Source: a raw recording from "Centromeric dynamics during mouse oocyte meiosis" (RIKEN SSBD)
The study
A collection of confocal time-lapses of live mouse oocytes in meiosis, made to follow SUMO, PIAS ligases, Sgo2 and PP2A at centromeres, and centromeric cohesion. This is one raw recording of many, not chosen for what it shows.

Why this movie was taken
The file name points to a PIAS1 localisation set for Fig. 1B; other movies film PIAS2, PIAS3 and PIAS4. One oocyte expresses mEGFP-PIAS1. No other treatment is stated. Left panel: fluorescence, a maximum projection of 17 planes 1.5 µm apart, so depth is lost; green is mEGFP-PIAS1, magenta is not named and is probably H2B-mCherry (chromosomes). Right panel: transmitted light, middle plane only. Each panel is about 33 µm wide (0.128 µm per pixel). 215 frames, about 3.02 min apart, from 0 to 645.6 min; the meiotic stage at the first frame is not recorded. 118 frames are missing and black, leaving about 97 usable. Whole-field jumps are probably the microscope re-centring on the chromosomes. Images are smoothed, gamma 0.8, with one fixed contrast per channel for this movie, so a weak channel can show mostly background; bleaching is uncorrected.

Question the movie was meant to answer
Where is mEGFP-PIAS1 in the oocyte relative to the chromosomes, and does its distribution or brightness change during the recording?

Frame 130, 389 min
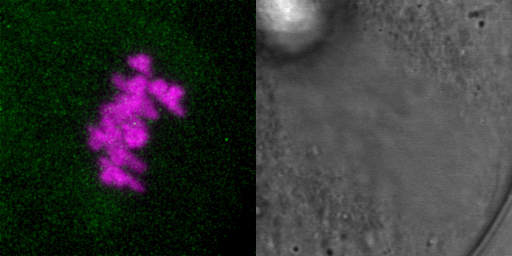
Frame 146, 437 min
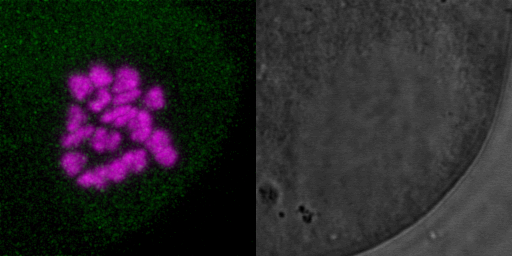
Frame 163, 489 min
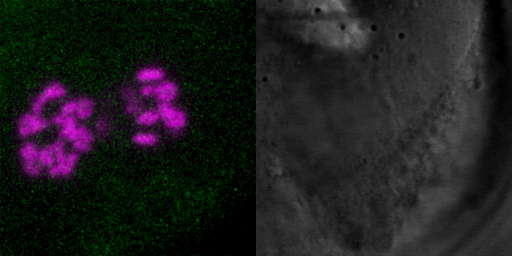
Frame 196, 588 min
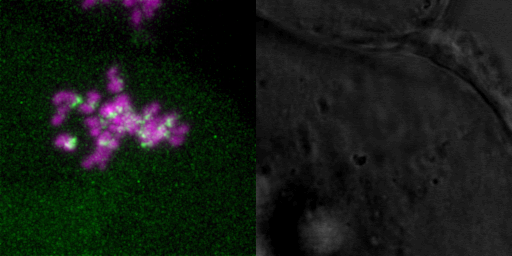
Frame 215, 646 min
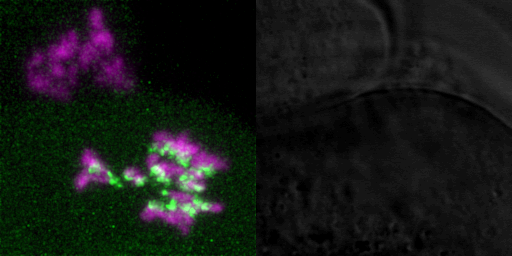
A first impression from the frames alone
PIAS1 foci form chains that run through gaps with little chromosome-marker signal, apparently linking separate dyads. Seen: at 624 min a string of foci runs along the lower dyads, including bright foci where the chromosome marker is very weak. At 646 min bright foci span the gap between the outlying body and a small neighbouring dyad, in line with the main group. Inference: PIAS1 may decorate thin, stretched pericentromeric chromatin or threads joining centromeres of different chromosomes, or a chromatin-free assembly such as outer kinetochore or spindle-pole material. Threads between centromeric regions of different chromosomes have been described for mouse satellite DNA, but PIAS1 on such links is not explained by the background. Overlap of dyads in the projection could mimic a chain.

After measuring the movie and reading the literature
PIAS1 chains look like aligned centromere tips
In one maturing mouse egg, PIAS1 spots that seem to string chromosomes together are best read as PIAS1-coated ends of separate chromosomes lying in a row, because none of 10 gaps tested along the chains held unusually much PIAS1 compared with gaps between chromosome ends in a sister egg that shows no such chain, although depth was lost and a faint thread cannot be excluded.

The decisive test, whether foci in a row share a depth, cannot be run: only maximum projections exist. No centromere or spindle marker is present either. What follows concerns one oocyte, seven usable frames.

After the first meiotic division PIAS1 gathers in bright spots on the chromosomes kept in the egg. The first reader saw spots in strings, some across gaps with little chromosome marker, and asked whether PIAS1 coats threads joining different chromosomes.

The rows are real: foci of about 150-250 stand on a background near 20. Foci with little H2B are rare: 2 of 226 are below 30% of the chromosome level and none below 10%. Both lie on a faint H2B tail of the outlying body, visible once red is stretched.

A link is not supported. At frame 211 the gap beside the outlier is 1.7 um long, with green falling to 27 and H2B to 4; it then narrows and at frame 214 the two bodies touch. I measured the best-connecting green path across ten chain gaps. In all ten, 41-84% of distance-matched gaps in the sister oocyte L9 were at least as green.

Some measurements point the other way. Green in the open gaps at frames 212-215 stays at 40-54 rather than 20. At 624 min a 0.3 um stretch has green 94-99 over H2B of only 16-18. One of 50 gaps exceeded all matched L9 gaps, but it lies within the outlier's own tail. Against the few L11 gaps, two chain gaps are rather bright. An earlier, cruder pairwise test also gave maxima above L9.

L9 helps with appearance: it stays one undivided plate, yet PIAS1 sits in discrete spots on outer chromosome ends, and 5-14% of its area is on weak H2B, more than the 0-5% here. It is at an earlier stage, so it cannot control for meiosis II links. L11 shows rows again, and isolated dyads with a focus at an H2B-poor end and no partner, although none of its 178 foci falls below 30% H2B.

I conclude that PIAS1 marks one end of each dyad, probably centromeric, and that ends lying in a row are joined by projection and blur. Stretched pericentromeric chromatin in the outlier's tail is plausible but untested. The tether and the chromatin-free assembly are not supported, though a thread below detection remains possible.

The source, probably Ding et al. 2018, is cited for a SUMO/PIAS role in keeping pericentromeric cohesin but could not be opened. The nearest paper opened describes centromere fibres between chromosomes in LSH-null oocytes, without PIAS1. Nothing demonstrated here is new.

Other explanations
1. A PIAS1-coated tether between centromeres of different dyads: about 0.08. For: alignment; the outlier nears the group; green above background in gaps at f212-215. Against: f211 gap nearly at background (27 versus 20, SD 8); 0 of 10 chain gaps unusual versus L9. A tether thinner than the blur is untested.
2. Chromatin-free assembly (outer kinetochore, spindle-pole material): about 0.05. For: two foci at 24-27% H2B. Against: 0 of 226 foci below 10%, and both sit on an H2B-positive tail. Blur from the body could supply some of that H2B. Kinetochore versus pericentromere cannot be separated here.
3. Channel misregistration as main cause: about 0.02. Against: green is displaced inward on both top and bottom rows of f215 and outward on both sides in L9, so not one common shift. Not measured with beads; chromosome motion between channels could add.
4. Some foci chained by chance overlap of dyads at different depths: part of the best explanation and not separable from true side-by-side alignment in a projection; remaining about 0.02 for anything else.
Display scaling also contributed: foci that look bare in the composite show faint H2B when red is stretched.

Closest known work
Nearest opened: PMC7478982 (passages read): LSH-null mouse oocytes show fused centromere/kinetochore domains of different bivalents and stretched CENP-A/CREST fibres. Same: centromere-centred contacts between chromosomes in mouse oocytes. Differs: mutant, fixed, centromere-marked, no PIAS1. Left as new: nothing demonstrated; a PIAS1-coated link would be new but is not supported.
PMC12436617 (passages read): cites Ding et al. 2018 that SUMO and PIAS are needed to keep pericentromeric cohesin after anaphase I, targets unknown; no links between dyads in the passages read.
PMC7617652 (passages read): SGO2-PP2A and REC8 at centromere cups and a bridge between SISTER centromeres in human oocytes; within one dyad, not PIAS1.
PMC2944790 (passages read): stretched pericentric heterochromatin in ATRX-depleted zygotes; not PIAS1.
PMC8013787 (passages read): bipolar pull on sister centromeres, background only.
PMC5222697 (abstract only): the PIAS protein GEI-17 in the C. elegans oocyte ring complex; different organism and structure.
PMC8629431, PMC9656630 (opened, no SUMO/PIAS match).
Ding et al. 2018: not opened. Satellite-DNA threads between mouse chromosomes: searched, no describing paper retrieved; a further search was refused.

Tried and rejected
Zero-H2B peaks in a check were dim specks; a check required brighter peaks and at least 6 connected pixels, and in this movie none below 10% remained (two remained in L9). Distance-beyond-edge is spoiled by specks in f208 and in L9 f204 and f217. The first pairwise-gap test pooled overlapping pairs; there the largest values in this movie (0.68; 0.34 at 2.3 um) exceeded the L9 maxima (0.39; 0.21), which went against my reading. It was repeated with neighbour-only pairs and distance matching, where 1 of 50 exceeded all matches, and with curved paths. Matched gaps are not independent: the same foci recur across frames. L9 pairs were not checked individually to be on different chromosomes. L11 offers too few gaps (0-7 per comparison). L3 failed as a replicate; PIAS2 L1 is not decisive. No focus in the chain could be tested at single-plane depth.

